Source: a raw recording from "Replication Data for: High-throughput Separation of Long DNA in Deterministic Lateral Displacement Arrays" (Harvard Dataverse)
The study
The authors pump purified, stained DNA of several lengths through PDMS micropillar arrays (deterministic lateral displacement, a size-sorting principle in which objects above a critical size are pushed sideways by the pillars while smaller ones follow the flow). They vary length, concentration and flow speed. There are no cells; transport is passive.

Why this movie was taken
It is one of many recordings, each at one pressure, made to measure the sideways position of DNA at the array inlet or outlet. This one belongs to the higher-concentration 5 kbp sample (327 µg/mL; about 0.64 of the overlap concentration), outlet region, 100 mbar, mean speed in the gaps about 630 µm/s. Sample enters along one side beside DNA-free buffer. Flow is bottom to top (inferred). Grey is widefield fluorescence of YOYO-stained DNA; pillars are unstained (pitch about 18 µm, gaps 2.8 µm, row shift 1/50). 10x, 1.6 µm/pixel. 220 consecutive raw frames, 101.7 ms apart, 18.82 to 41.10 s of a 60 s recording; exposure 100 ms. Flow start time is unknown. DNA moves over half a pitch per frame, so it is blurred and apparent pattern motion may be aliased. Fixed contrast, gamma 0.7; brightness is not comparable between movies.

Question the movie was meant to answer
Where across the array is DNA of this length and concentration found at the outlet at this flow speed?

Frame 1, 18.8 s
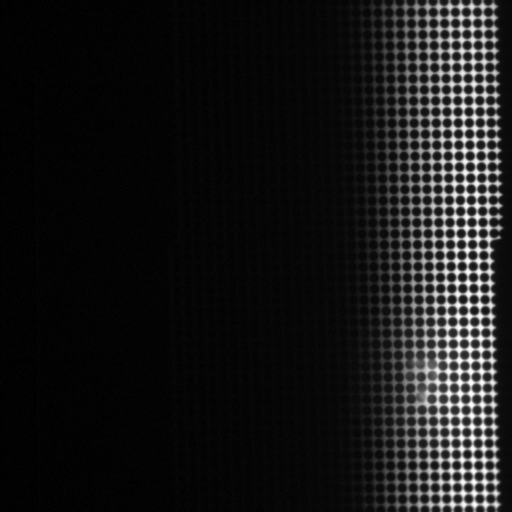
The system is a crowd of flexible molecules rather than cells: YOYO-stained 5 kbp DNA coils carried passively by pressure-driven flow between PDMS pillars. A relaxed coil this long is a little under half a micrometre across (radius of gyration about 0.22 µm for 5.9 kbp, PMC6432451), several times narrower than the 2.8 µm gaps. Each pillar row is offset by one-fiftieth of a pitch, so small objects should follow the streamlines, while objects above a critical size (about 0.6 µm by the usual rigid-sphere estimate) are bumped along the tilted columns. DNA can deform in flow, and at 0.64 of the overlap concentration neighbouring coils probably interact, so rigid-sphere rules may fail. The experiment asks where such DNA ends up at the outlet.

Flow start is unknown, but DNA already fills the outlet from end to end along one side of an array about 30 columns wide. It is most concentrated in the third or fourth lane from that side wall, about 45 µm in; the wall lane itself is 10–20% dimmer, and beyond the peak DNA declines over many columns into nearly DNA-free buffer. If flow runs as inferred, the columns lean away from that wall, so bumping would carry DNA toward the dim side. Most DNA therefore seems little displaced, provided it entered along this wall, but the slightly poorer wall lane and the broad gradient leave room for partial displacement. Several pillars look hazy, probably because DNA occupies a local defect above or below them, or has stuck there.

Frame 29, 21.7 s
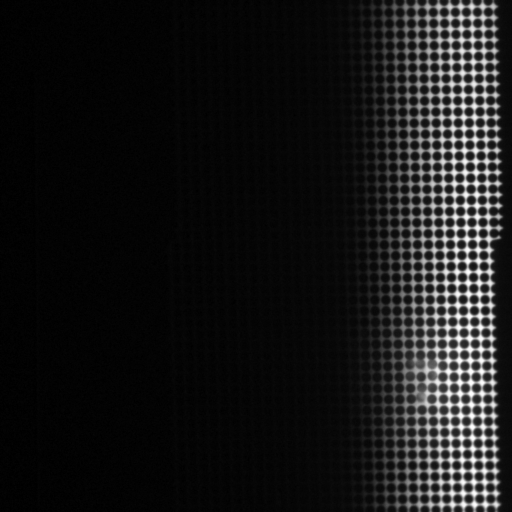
The DNA distribution stays steady for these 2.9 s while the DNA itself keeps moving. The crowd remains densest a few lanes in from the same side wall and fades over the same columns toward the buffer, with no front, pulse or lasting sideways shift. Within it, very faint irregularities, about 0.1% of the local signal, drift along the columns in the inferred flow direction. From the gap speed and pillar geometry, I estimate that flow has renewed most of the DNA in view. The profile is therefore maintained by continuous throughput: new coils keep arriving in the same proportions across the array, so this position looks representative of the outlet at this pressure.

A free coil of this length should diffuse only a few micrometres in that time, less than one pillar pitch. The wide gradient was therefore probably built up over the longer path upstream, by diffusion, flow-driven mixing or partial bumping; a steady profile cannot separate these.

The hazy pillars keep their pattern, so that DNA is either stuck or replenished within a fixed defect, and it shows no sign of growing into a clog.

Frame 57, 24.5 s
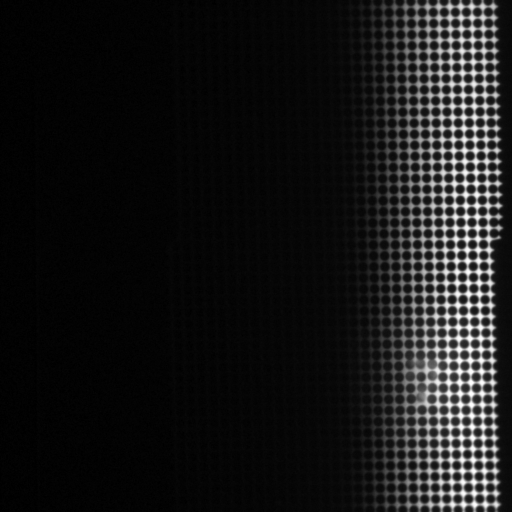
The DNA stream remains steady: over another 2.8 s the coils keep the same gradient from the dense lanes near the side wall into the buffer, with no lasting sideways shift and no strong bands of rich and poor DNA. In related pillar arrays, much longer DNA forms large concentration waves at high flow speed, but those solutions were above the overlap concentration (lambda DNA, 48.5 kbp, about four times overlap, PMC10893274), and in sorting arrays like this one the waves were met with fragments longer than 20 kbp (PMC10603618).

Here the DNA is below overlap, and the coils are probably too short and the flow too slow for that. Scaling from longer DNA, I estimate that a 5 kbp coil relaxes in about 1–2 ms, whereas average shear in the gaps is a few hundred per second. Coils should therefore stretch little on average and recover between pillar rows, storing little elastic stress. Fluctuations shorter than the 100 ms exposure would be averaged out, so only large or slow waves are ruled out.

The hazy pillars keep the same pattern, again with no sign of accumulating DNA.

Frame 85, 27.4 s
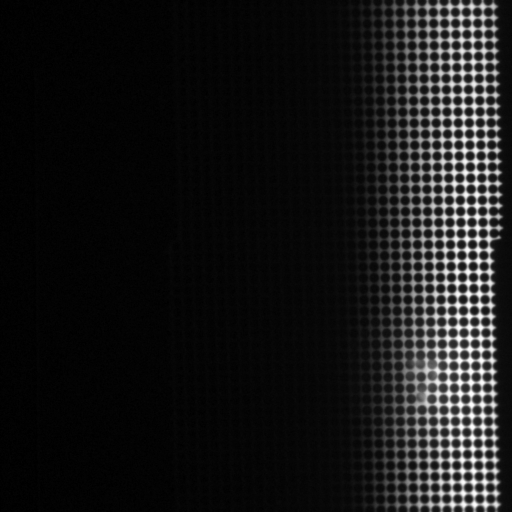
The DNA stream stays unchanged for another 2.9 s. Coils remain densest a few lanes in from the side wall and fade over the same columns, and the hazy pillars keep their pattern. Counting the space between pillars, I estimate that flow refills this view in about 4 s, so the 8.6 s seen so far covers roughly two complete fillings, which strengthens the case for a steady outlet distribution.

About 46 pillar rows are in view, so even a fully bumped coil would move sideways by less than one pitch here. That is small beside a gradient many columns wide, so the transport mode cannot be read from this stretch alone and needs comparison with the inlet.

At the pillar faces, shear could exceed 1,000 per second, about enough to stretch coils briefly. Such stretching would be blurred out here, and no sustained wave of DNA-rich and DNA-poor bands appears.

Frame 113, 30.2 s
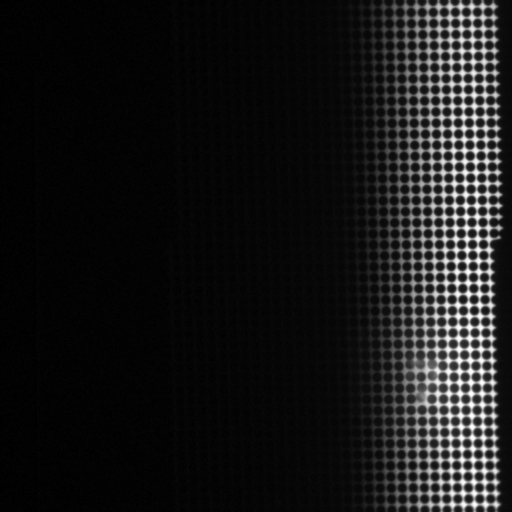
The DNA stream keeps the same steady distribution for another 2.8 s. Coils stay densest a few lanes in from the side wall, the gradient into buffer spans the same columns, and the hazy pillars show no added DNA. At my estimated 4 s per filling, the view has now been refilled nearly three times.

The step in that wall offers a clue about transport. The faint irregularities in the DNA keep drifting in the inferred flow direction, in which the columns lean away from the wall and a new column starts at the step. Fully bumped coils would follow the older columns and leave the new lane poor in DNA. Yet a few rows beyond the step the new lane is only about 17% dimmer than the next lane in and about 25% dimmer than the third. Many coils near the wall are therefore probably crossing between columns with the fluid, which supports the earlier inference of little displacement, while the modest deficit leaves room for some partial bumping. Blurred light from adjacent gaps, which reaches the outermost lane from one side only, or altered flow at the wall, makes the size of that deficit uncertain.

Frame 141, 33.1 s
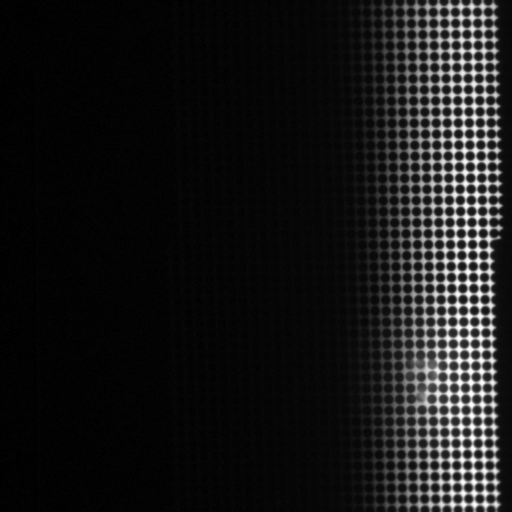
The DNA stream holds its steady state for another 2.9 s. Coils keep the same dense side and the same gradual decline into buffer, and small brightness differences between frames do not build into a front, a band or a sideways shift. Over the 14.3 s seen so far, about three and a half fillings by my estimate, the supply of DNA and buffer upstream has evidently stayed balanced.

The hazy pillars now tell us more. DNA there keeps its pattern and does not fade relative to the lanes around it. Stuck YOYO-stained DNA would be lit continuously and could bleach, whereas passing coils stay in view for only seconds. The same pillars are hazy when DNA ten times more dilute passes at this pressure, with nearly the same brightness relative to the neighbouring gaps, as expected if the haze is passing DNA. At 1,000 mbar the pillar outlines vanish over a patch roughly 250 µm across around the same spot, as if the pillars there were not sealed to the facing surface and pressure opened a gap. Fresh DNA seeping over unsealed pillars is therefore the likelier reading, although a little stuck DNA cannot be excluded. Either way, the defect leaves no obvious DNA-poor wake in the neighbouring lanes, so at this pressure it probably disturbs the overall outlet distribution little.

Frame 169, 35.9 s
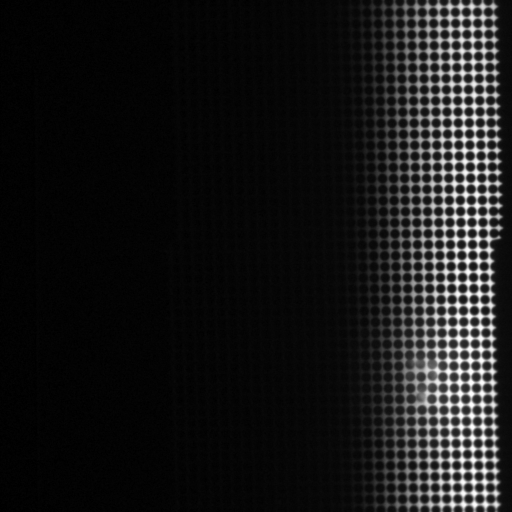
The DNA stream remains steady over this 2.8 s. Coils stay densest a few lanes in from the side wall and thin out across the same columns, and the hazy pillars neither gain DNA nor lose it noticeably. Differences between frames come and go without building into a band or shift. Over 17.1 s, a little more than four fillings by my estimate, nothing suggests that the outlet distribution is still settling.

The gradient also means that coils experience different crowding across the array. The sample's 0.64 of the overlap concentration is probably an upper limit, approached only in the brightest lanes if at all; toward the buffer, coils should be far enough apart to act almost independently. Any effect of crowding on viscosity or displacement should therefore be strongest in those lanes. DNA shows no sharp boundary between crowded and dilute lanes, so within this stream any such effect is gradual. Compared with a tenfold more dilute sample at the same pressure, however, this DNA reaches farther from the wall (half-maximum about 134 against 116 µm) and its edge is broader (about 115 against 90 µm from 90% to 10%). Crowding may therefore widen the stream, directly or by raising viscosity and slowing the flow, though with one recording of each a different inlet balance could do the same.

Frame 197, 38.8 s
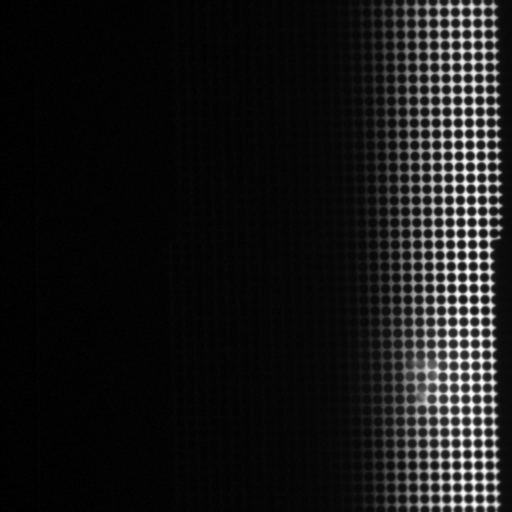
The DNA stream is unchanged over this 2.9 s. Coils stay densest a few lanes in from the side wall and thin out across the same columns, and the hazy pillars neither gain nor lose DNA noticeably. At 20 s in all, about five fillings by my estimate, the outlet position is a steady one at this pressure.

The gradient's width now helps narrow its cause. DNA falls from 90% to 10% of its peak over about 115 µm, or six to seven columns. If a 5 kbp coil diffuses at 2–3 µm²/s, diffusion alone would take several minutes to blur a sharp edge that far, equivalent to roughly 10 cm of array at this flow. That is probably longer than the device, although its length is not given. Time in the array still matters: in recordings of tenfold more dilute DNA the edge narrows from about 125 µm at 20 mbar to 90 µm at 100 mbar and 65 µm at 1,000 mbar, and its position moves toward the wall. Diffusion, or bumping that is stronger in slow flow, therefore probably supplies part of the spread here, with flow-driven mixing around the pillars, crowding or an edge already broad at the inlet supplying the rest.

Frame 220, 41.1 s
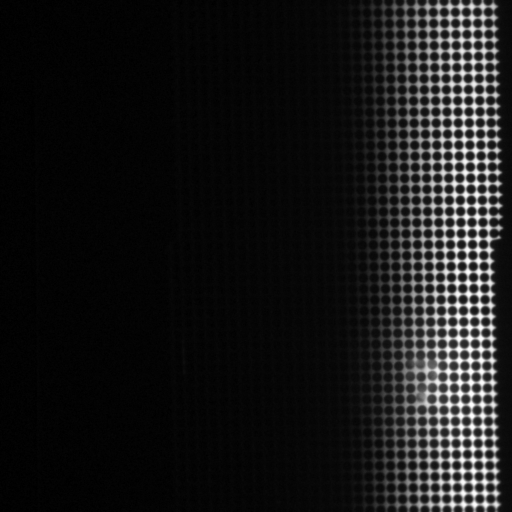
The DNA stream ends this excerpt as it began. Over these last 2.3 s, coils keep the same dense lanes near the wall and the same fade into buffer, with no band, front or lasting shift, and the hazy pillars keep their pattern. Over the 22.3 s the whole stream, haze included, has brightened by only about 2%, too evenly to be a redistribution.

One rare passenger now shows the flow directly. From 40.7 s a single bright DNA object, probably an aggregate or an unusually long molecule, enters on the otherwise nearly DNA-free side and travels along the second lane from the opposite wall in the inferred flow direction. It covers about 57 µm per frame, or 560 µm/s, and leaves a streak of nearly that length in each exposure, close to the stated gap speed. It stays in one tilted column for its whole visible path. Its place far across the array is what a fully bumped large object would reach if it entered with the sample, but the path seen spans only about a dozen rows, and a stray particle in the buffer would look the same.

For the question asked, 5 kbp DNA at this concentration and pressure leaves mainly within about 135 µm of the wall, peaking about 45 µm in, with a tail to about 200 µm. If it entered along this wall, most coils probably followed the fluid, with diffusion, mixing or partial bumping supplying the tail. Some of the brightest gaps reach the display limit, but unsaturated lanes elsewhere in view peak in the same place. Only the inlet profile can give the actual displacement.

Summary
Pressure drives YOYO-stained 5 kbp DNA coils passively between PDMS pillars. Each row is shifted by one-fiftieth of a pitch, so objects above about 0.6 µm (a rigid-sphere estimate) should be bumped along the tilted columns, while smaller ones follow the fluid. A relaxed coil should be slightly below that size, although crowding and stretching could change how it behaves.

From 18.8 to 41.1 s the DNA distribution stayed steady. Coils were densest in the third or fourth lane from one side wall, slightly sparser in the wall lane, and thinned over many columns into nearly DNA-free buffer. No front, lasting shift, large wave or growing clog appeared, and the hazy pillars kept their pattern. DNA was moving throughout: faint irregularities drifted in the inferred flow direction, and from 40.7 s one bright DNA object crossed part of the buffer side at about 560 µm/s. By calculation, flow refilled the view about five and a half times, so continuous supply maintained the profile. The gradient was probably created upstream by diffusion, flow-driven mixing, partial bumping or a broad inlet edge; diffusion alone seems too slow, but in dilute recordings the edge narrows from 20 to 1,000 mbar, so time in the array contributes.

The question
The movie answers this partly. DNA position is clear: in an array about 30 columns wide, coils peak about 45 µm from the wall, fall to half at about 134 µm (seven to eight columns) and to a tenth at about 197 µm (11 columns). The half-maximum moves by less than 1 µm from 18.8 to 41.1 s, so this is not a passing state. These positions are measured with the display gamma undone; a few gaps are saturated, so raw intensities would refine the peak. Tenfold more dilute DNA at the same pressure reaches half at about 116 µm, with a sharper edge.

How far the coils were displaced is not answered. If they entered along this wall, most were probably displaced little, and the slightly poorer wall lane hints at some partial displacement, but the inlet profile and array length are needed.

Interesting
1. DNA fills the new lane just beyond the wall step in all frames, at about 80% of the brightness of the next lane. Coils there probably cross between columns with the fluid, with perhaps some bumping. Moderate confidence; wall flow or blurred light could mislead. Test with single labelled coils at low concentration and with beads above and below the critical size.

2. The crowded DNA forms no visible waves, although longer DNA above its overlap concentration can do so in related arrays (PMC10893274, PMC10603618). This sample is below overlap, and its coils probably relax too quickly to store much elastic stress. I am confident that large, slow waves are absent, but not about the cause; blur hides rapid ones. Test with millisecond exposures, higher pressure, longer DNA and a more viscous buffer.

3. A few pillars stay hazy. The same pillars are hazy to a similar degree with tenfold less DNA, and at 1,000 mbar the pillar outlines vanish around them, so DNA probably seeps over unsealed pillars rather than sticking there. Moderate confidence. Test by bleaching the spot, flushing with buffer and imaging pillar height confocally.

4. A lone bright object travels in the second lane from the opposite wall, keeping to one tilted column from 40.7 s to the end. It may be a fully bumped aggregate or long molecule. Low confidence, because its entry point is unseen and it could come from the buffer. Test by counting such objects across the array at inlet and outlet.

